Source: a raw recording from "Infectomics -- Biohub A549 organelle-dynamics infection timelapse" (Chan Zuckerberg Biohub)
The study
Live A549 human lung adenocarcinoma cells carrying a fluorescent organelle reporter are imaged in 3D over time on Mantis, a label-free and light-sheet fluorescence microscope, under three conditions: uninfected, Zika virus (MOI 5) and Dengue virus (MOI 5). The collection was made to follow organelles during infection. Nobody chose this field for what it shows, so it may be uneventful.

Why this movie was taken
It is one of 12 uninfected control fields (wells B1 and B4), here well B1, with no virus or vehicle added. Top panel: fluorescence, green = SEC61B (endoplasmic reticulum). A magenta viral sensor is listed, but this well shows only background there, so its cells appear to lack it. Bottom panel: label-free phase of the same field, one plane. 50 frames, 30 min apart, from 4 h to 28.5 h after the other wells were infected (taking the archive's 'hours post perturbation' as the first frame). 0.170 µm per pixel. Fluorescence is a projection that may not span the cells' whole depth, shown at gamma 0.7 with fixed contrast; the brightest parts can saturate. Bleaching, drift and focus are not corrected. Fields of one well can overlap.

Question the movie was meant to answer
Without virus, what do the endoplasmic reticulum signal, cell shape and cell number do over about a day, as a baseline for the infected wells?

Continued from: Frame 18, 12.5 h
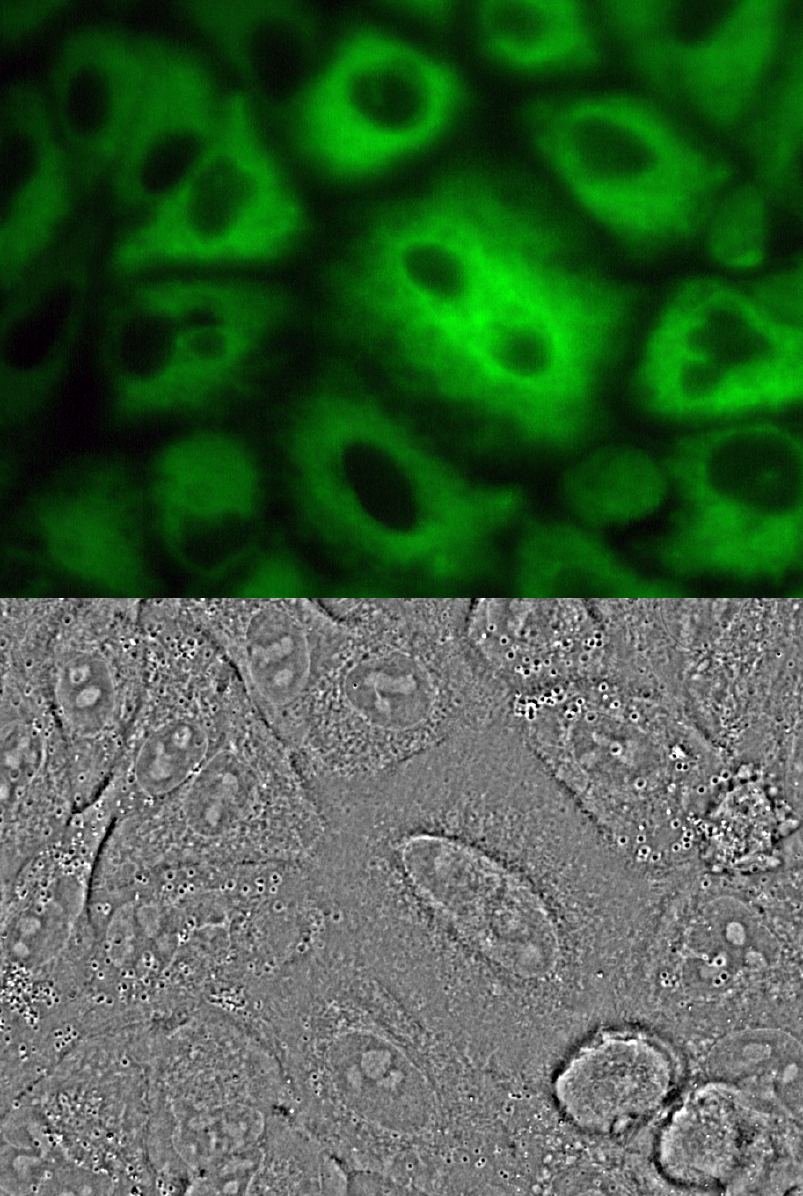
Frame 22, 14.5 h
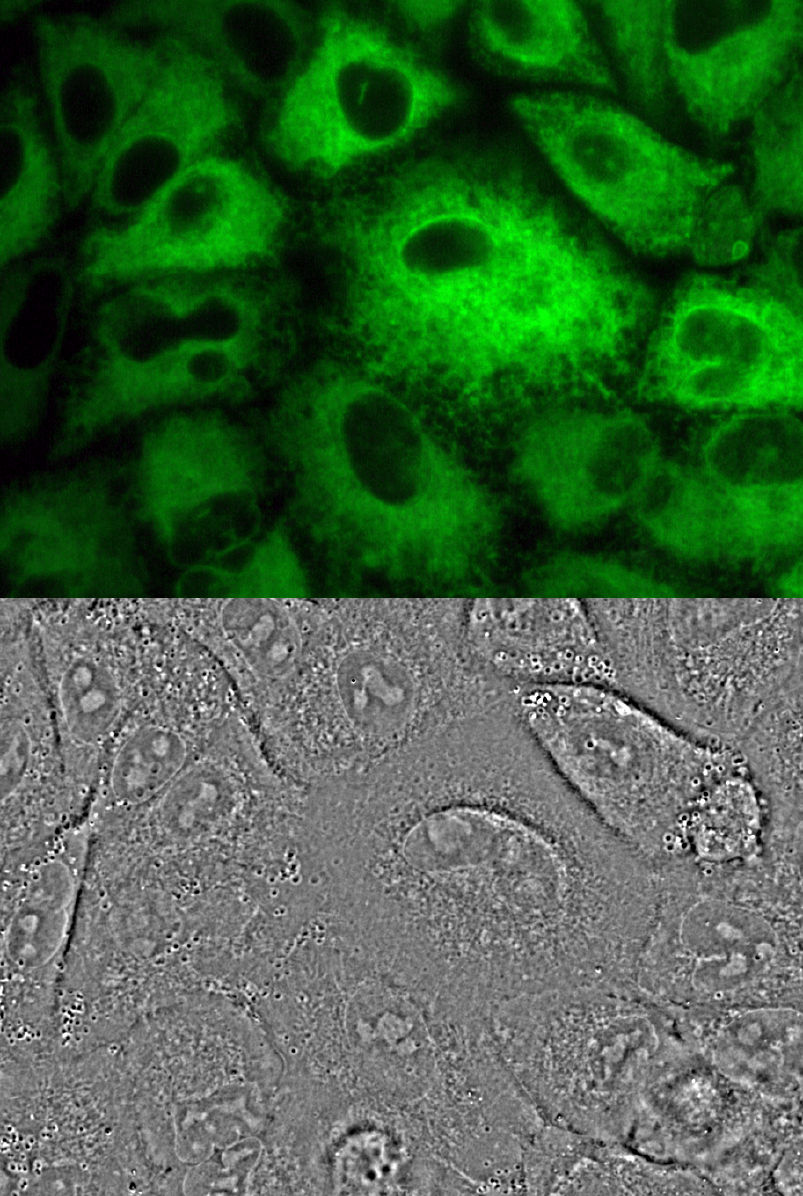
The lower-right cell is leaving mitosis, which strengthens my reading of cytokinesis. The left of its two rounded bodies flattens within half an hour, and its SEC61B signal widens. A small reporter-poor area appears at 13.5 h and becomes a larger, rimmed nucleus by 14.0–14.5 h, while phase shows irregular nucleoli. This fits a daughter nucleus importing proteins and expanding inside its reformed envelope, although a rising nucleus would look similar. A refractile body persists beside it, so the sister's identity stays uncertain: that body may be the earlier overlying material.

In the central cell, the nuclear pair turns and bends into an arch with granular cytoplasm in its hollow, probably through cytoskeletal forces on the nuclei. Its peripheral ER returns with focus, so 12.5 h was indeed blur.

The left-hand cell's two larger compartments join through a neck, favouring lobes; the third stays separate and could be a micronucleus. The granule-rich cell narrows and gains strong phase edges, probably by contracting and thickening.

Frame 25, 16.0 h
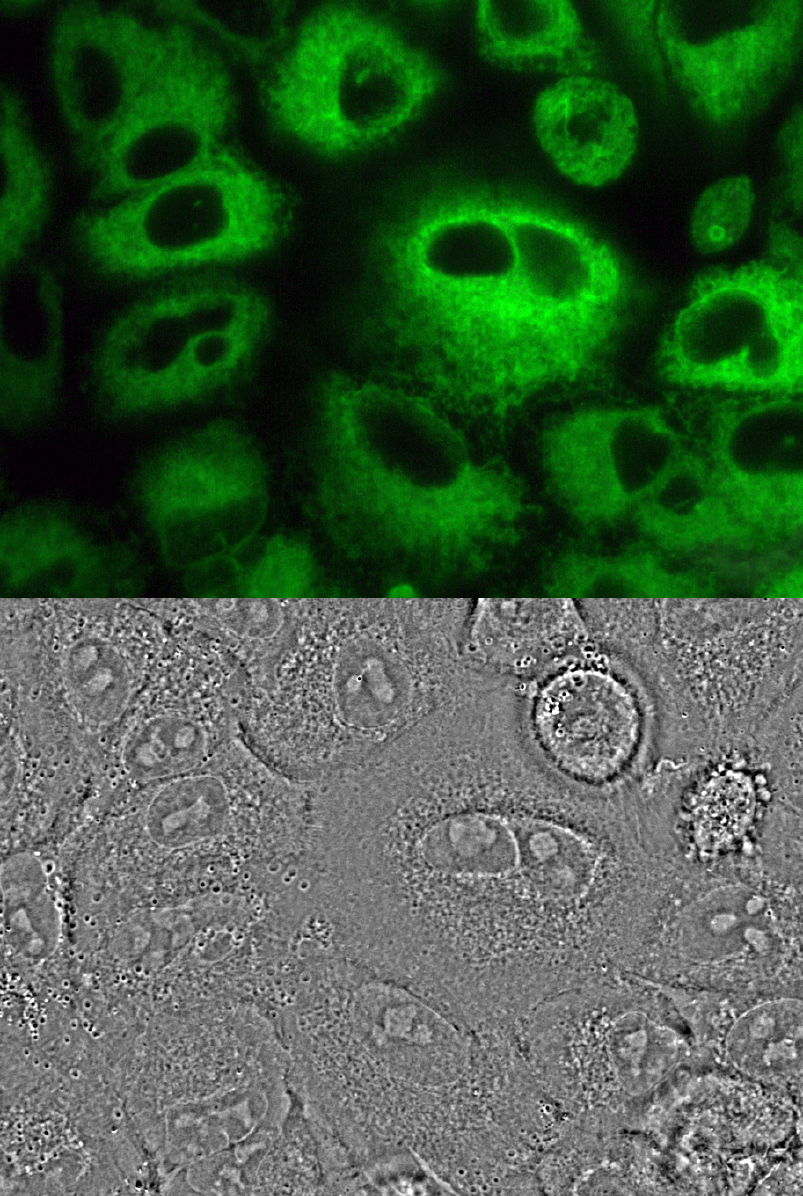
The granule-rich cell at upper right is probably entering mitosis. Still elongated, with a recognisable nucleus, at 15.5 h, it is a sharp-edged sphere by 16.0 h. Its smooth nuclear outline has given way to a ragged SEC61B-poor centre with ER packed around it, as expected when the envelope breaks down and ER is excluded from the chromosomes and spindle. Cortical tension and adhesion loss would drive such rapid rounding, so its earlier thickening may have been preparation. No chromosome plate is clear, so stress-induced rounding remains possible.

Rounding separates it from the right-edge body, which keeps its own SEC61B ring and a studded, granular surface, confirming a separate object, probably a dying cell or fragment.

At lower right, a second, smaller nucleus-like compartment enlarges across a thin boundary from the daughter's nucleus. It may be the missing sister, although the fluorescence is also sampling higher, which explains the central cell's emerging right nucleus and thinner margin.

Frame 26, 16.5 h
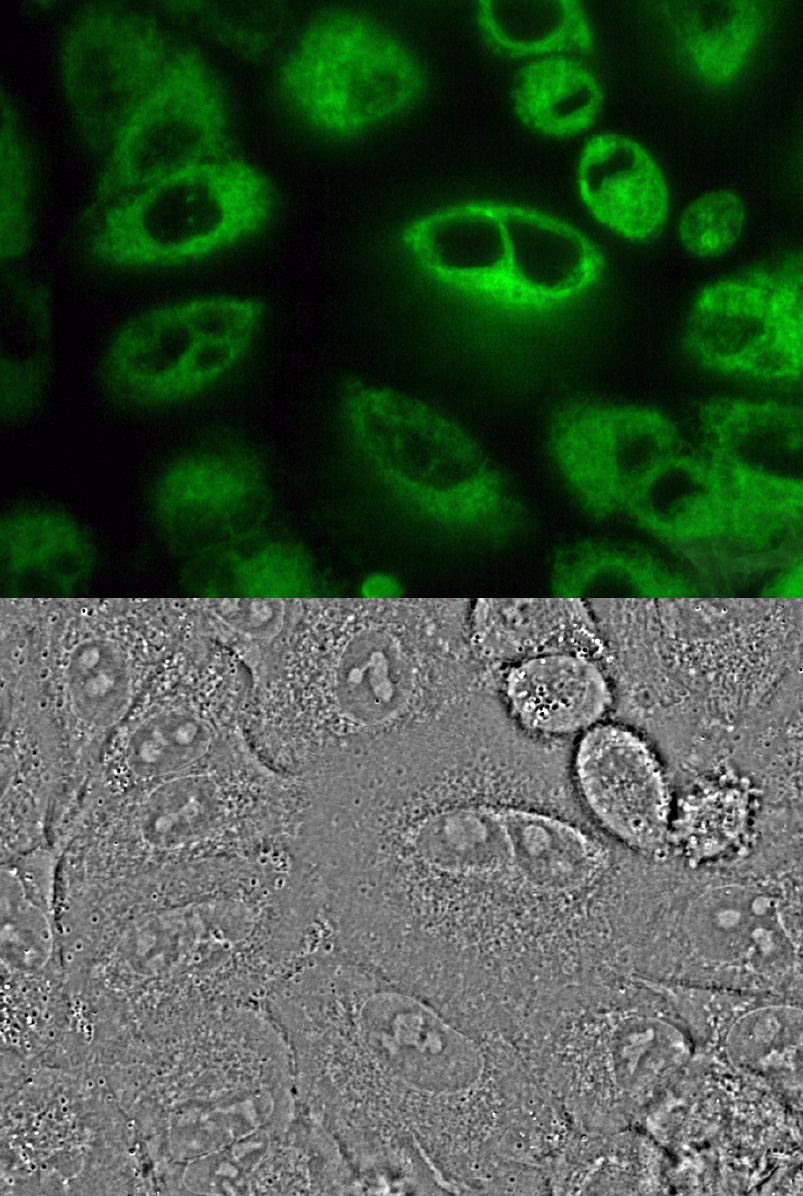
The granule-rich cell at upper right was in mitosis and has now divided, which rules out stress rounding alone. Its single sphere at 16.0 h has become two rounded bodies touching in phase, with SEC61B-filled cytoplasm separated between them. Each holds a SEC61B-poor bar lying roughly across the division axis, as expected for segregated chromosome sets still excluding ER. Anaphase and furrowing therefore fit within one 30-min interval. The daughters are probably in telophase, perhaps still joined by a midbody, with no clearly rounded nuclei yet.

The refractile granules go mostly to the upper daughter. They were already clustered on that side of the sphere, so uneven inheritance probably follows from their position. The lower daughter now abuts the studded right-edge body.

At lower right, the second compartment becomes larger and clearer at this higher level while its neighbour blurs, supporting a separate, higher nucleus. The central cell's ER shrinks to a collar around both nuclei, but its phase-visible cytoplasm remains spread, so this is again sampling height, not ER retraction.

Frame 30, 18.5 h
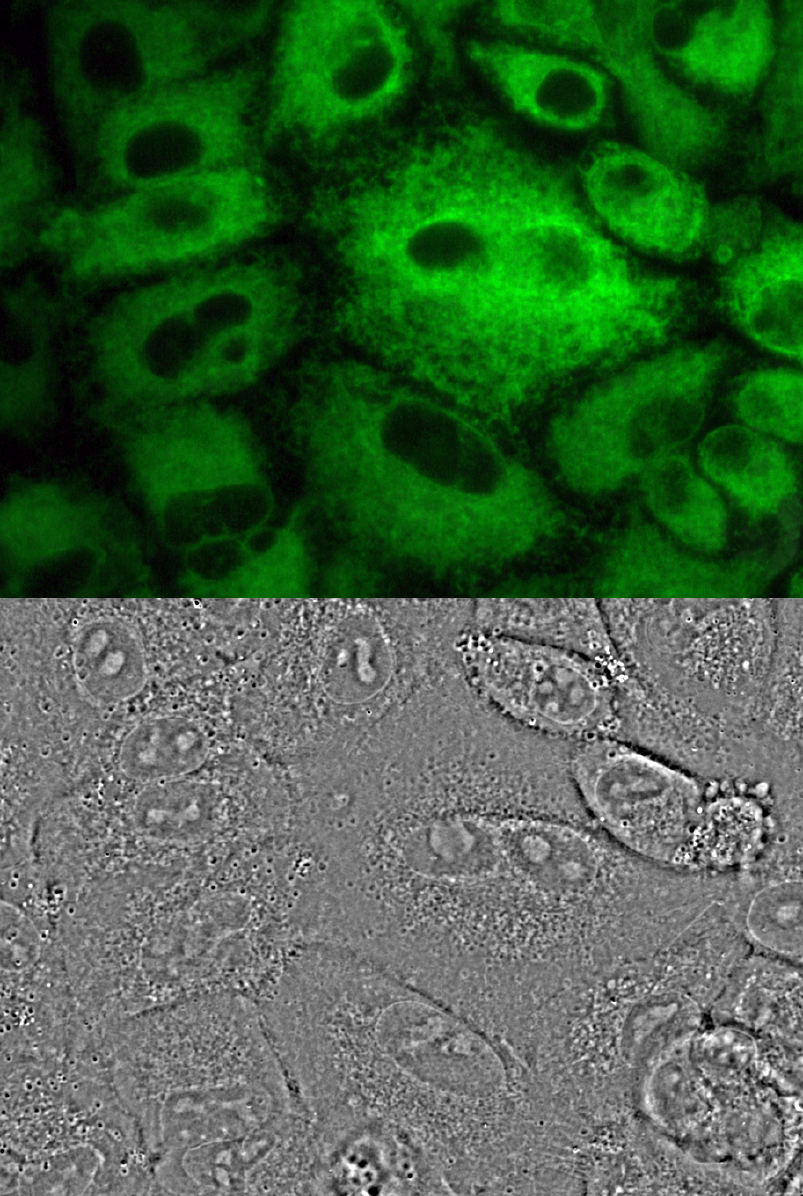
The upper-right daughters are leaving mitosis and rebuilding interphase nuclei. Their SEC61B-poor bars swell from 17.0 h into rimmed compartments and nucleoli become visible, as expected when ER-derived envelope closes around decondensing chromatin and import expands the nucleus. The upper daughter elongates fastest and has an oval nucleus by 17.5 h; the lower daughter's nucleus stays indented through 18.0 h. By 18.5 h a gap separates the cell bodies as both spread, although abscission itself is not resolved.

Two further divisions have probably occurred at the field edges. At lower right, the edge cell still has a nucleus at 17.0 h, is rounded with a ragged SEC61B-poor centre by 17.5 h, and by 18.0 h two adjoining bodies each contain a cleared region. Beside them, the suspected sister now has its own cell boundary, supporting a separate cell over a second nuclear compartment. At the top edge, a large spread cell becomes a sharp-edged round body by 17.5 h with no nucleus in view, and by 18.5 h it is flattening with a smaller, rimmed nucleus. Its sister would lie outside the field, so rounding with nuclear displacement remains possible.

The central cell's broadening ER and obscured right nucleus follow lower sampling, since its phase outline hardly changes.

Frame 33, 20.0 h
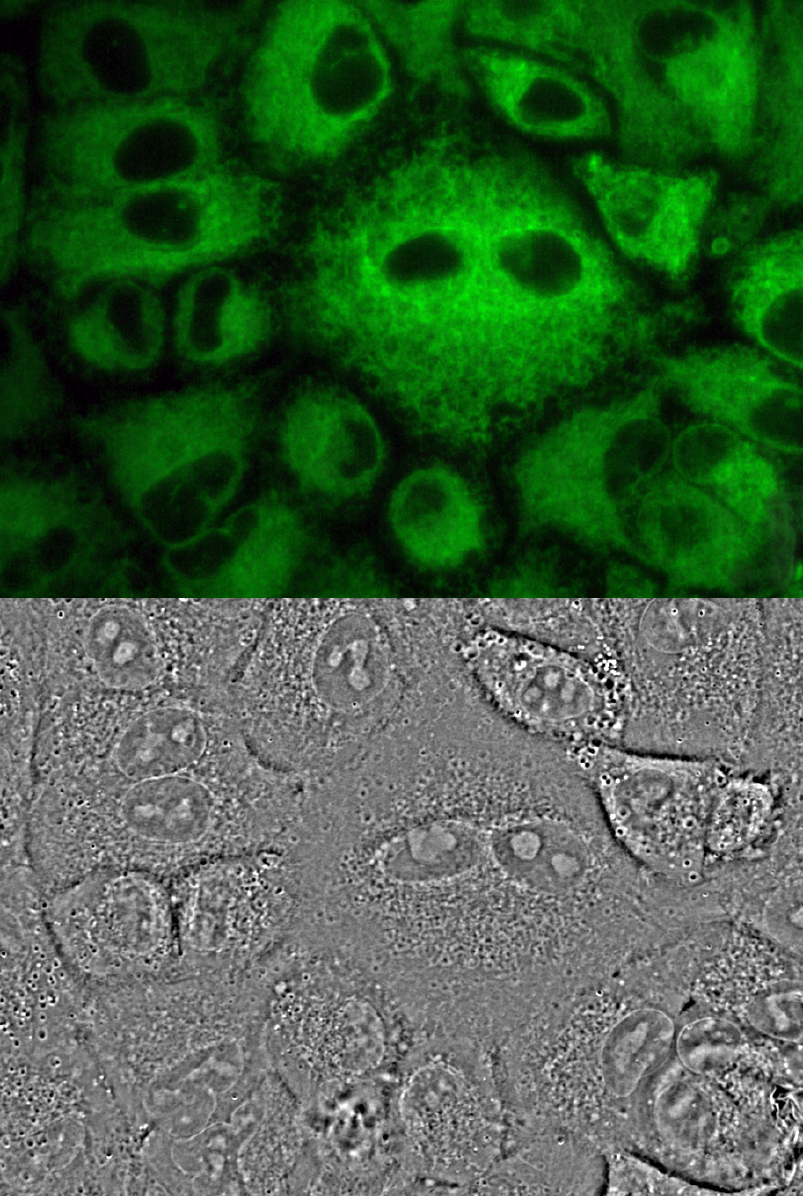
Two cells in this uninfected sheet divide, adding two cells to the field. In the left-hand cell with the multi-compartment nucleus and in the large cell below the central one, phase loses the nuclear outlines by 19.0 h while neighbouring nuclei stay clear, so their envelopes are probably breaking down, beyond the general SEC61B haze from lower sampling.

The left-hand cell is already retracting at 19.0 h. By 19.5 h it is round, with two separated chromosome bars marking anaphase. Its daughters now hold parallel, SEC61B-rimmed bars, fitting envelope reassembly. The multi-compartment nucleus therefore did not prevent an apparently bipolar division, although equal chromosome segregation cannot be judged.

The lower cell remains spread at 19.0 h, then rounds by 19.5 h with a ragged SEC61B-poor centre and fine, probable retraction fibres. Its two daughters are already apart and flattening by 20.0 h.

The central cell stays binucleate in interphase; its right nucleus clears as sampling rises. The lower upper-right daughter becomes angular as it respreads.

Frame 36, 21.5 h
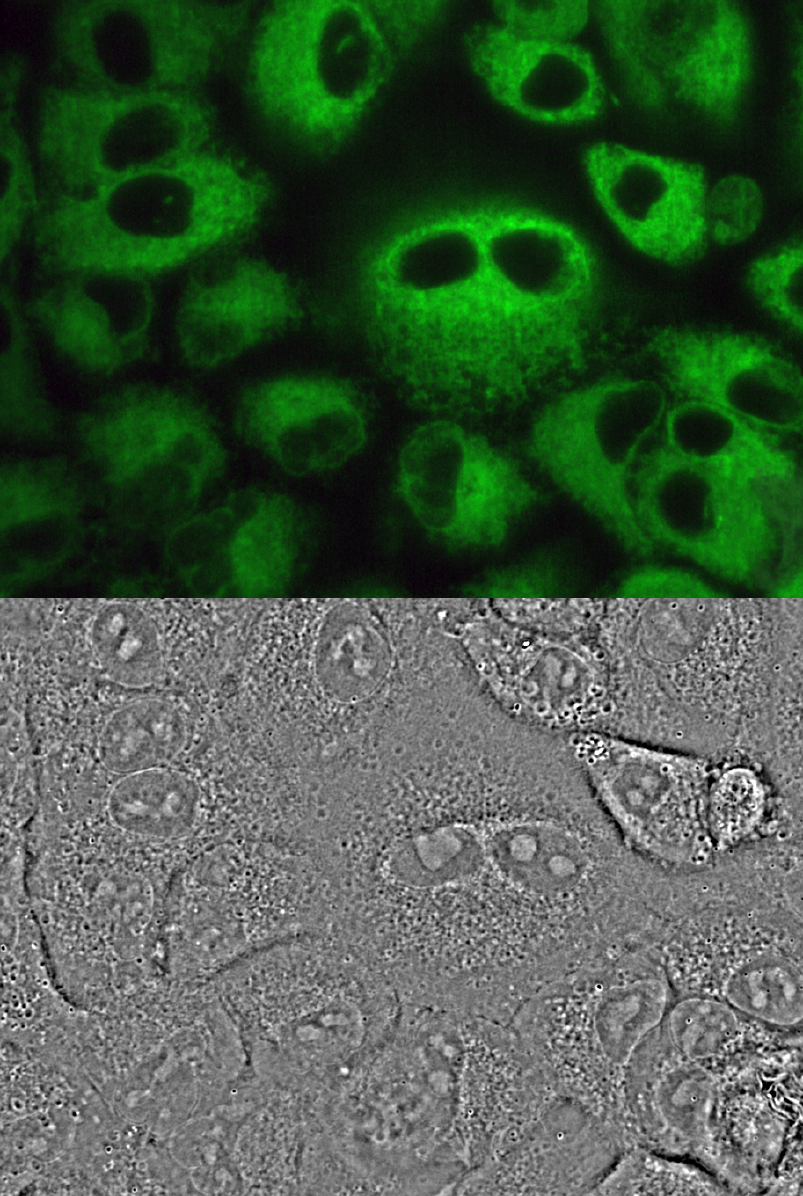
The newest daughters are re-entering interphase: ER-derived envelopes close around their chromatin while the cells flatten onto the substrate. In the left-hand pair, strong phase edges mostly fade and the SEC61B-rimmed bars are gone by 20.5–21.0 h, giving way to irregular nuclei. The right daughter's nucleus looks lobed, with two groups of nucleoli in phase, so the mother's abnormal nuclear shape may have recurred.

In the pair below the central cell, nuclei enlarge and nucleoli return by 20.5–21.0 h. They sit on facing sides, with most ER on the outer sides, probably because the cells spread apart with their nuclei trailing. The refractile debris comes to overlap the right daughter by 21.5 h; overlay or engulfment could explain this.

The upper-right granular daughter respreads. The studded body beside its sister blebs more prominently at 20.5–21.0 h, then looks compact, supporting a dying cell or fragment. The central cell's margin disappears only because sampling rises.

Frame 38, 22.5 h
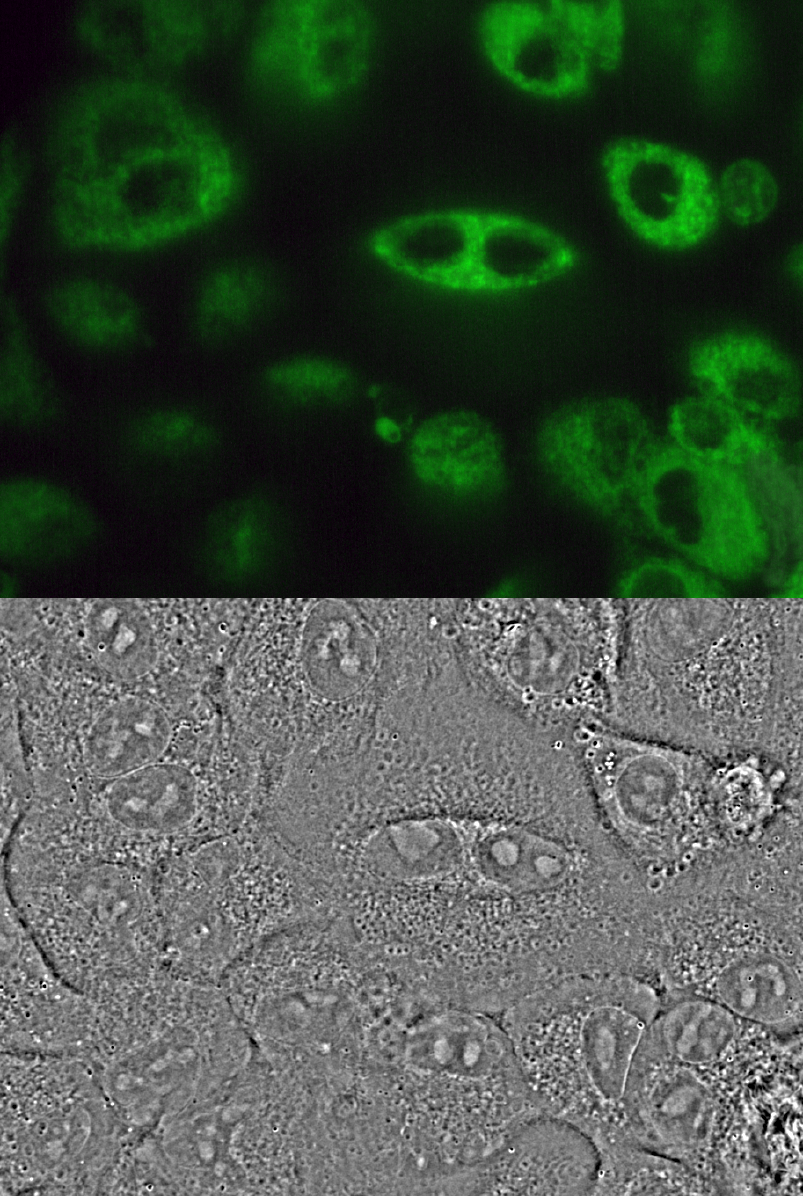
The sheet stays in interphase: SEC61B signal contracts to cell tops because sampling keeps rising, while phase still shows broad cytoplasm and intact nuclei. In the pair below the central cell, the right daughter's nucleus disappears beneath a textured ER dome, but its clear phase outline and nucleoli rule against renewed mitosis.

The debris I saw overlapping that daughter shifts clear of its nucleus by 22.0 h and lies at its upper-left side by 22.5 h, where compact SEC61B-positive bodies appear. This favours ER-containing fragments resting on the cells and carried by their movement, over engulfment.

The upper-right granular daughters keep respreading, as their thick phase edges weaken by 22.5 h. In the lower one, a nuclear indentation gives way to a SEC61B-positive tongue, probably an envelope fold seen at a higher level. The studded body beside it roughens again. At lower right, one nucleus narrows against a neighbour's border, probably compressed by the crowded cells.

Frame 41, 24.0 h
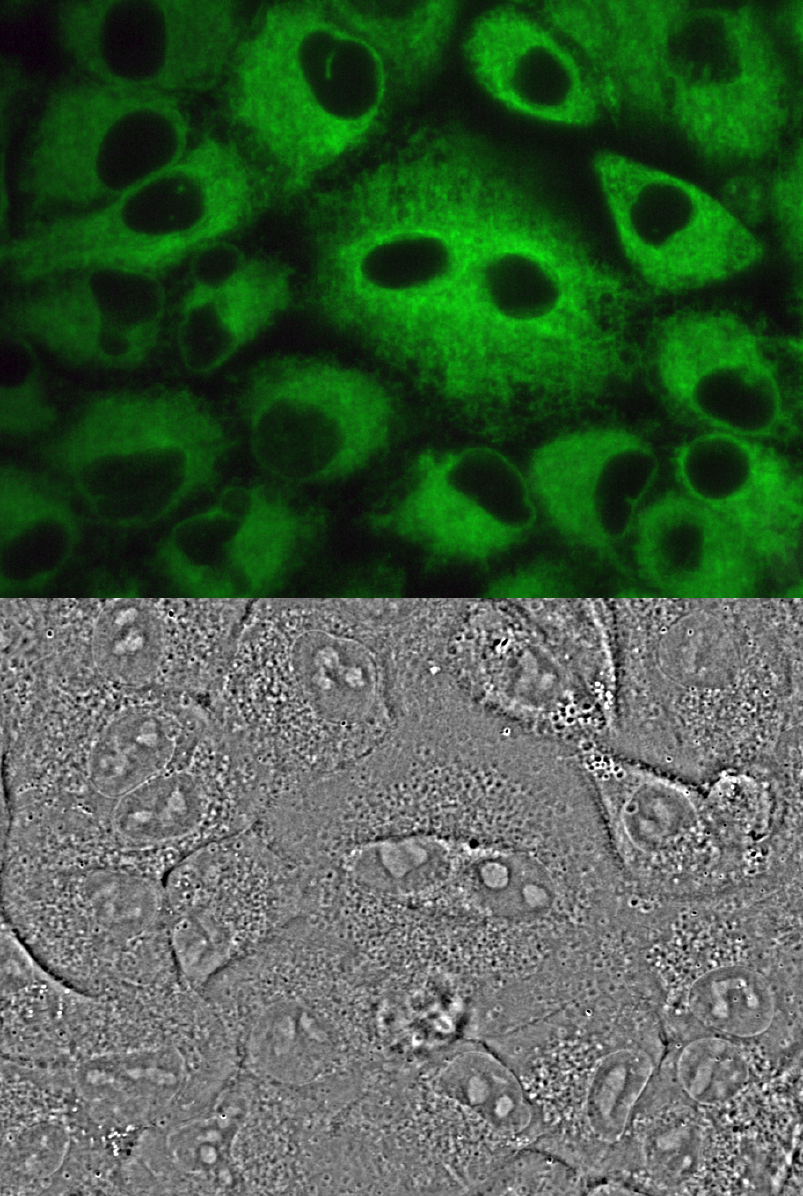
The sheet stays in interphase, and the main biological gain is a clearer view of the nuclei built after the recent divisions. In the left-hand pair, the left daughter's nucleus carries a small lobe joined through a neck with no strong SEC61B wall, while membrane separates two compartments in the right daughter, although they could connect at another height. This fits recurrence of the mother's abnormal nuclear shape, through lobed reassembly or chromosome missegregation. However, the lower-left cell that divided at 10.5 h had a smooth nucleus in view and still left a daughter with a compartmented one, so an abnormal mother is not required.

Peripheral tubules return around the central cell at 24.0 h because sampling drops, after blur at 23.5 h; its phase outline barely changes, so this is not ER growth. Below it, the right daughter's nucleus shifts away from its sister, leaving ER mostly on the inner side, so the earlier outward ER was temporary.

The compact SEC61B bodies beside that daughter disappear at the lower level while the debris persists in phase, supporting fragments resting on top. The granular daughter's envelope tongue shrinks, fitting a fold confined mainly to its upper nucleus. No division is visible.

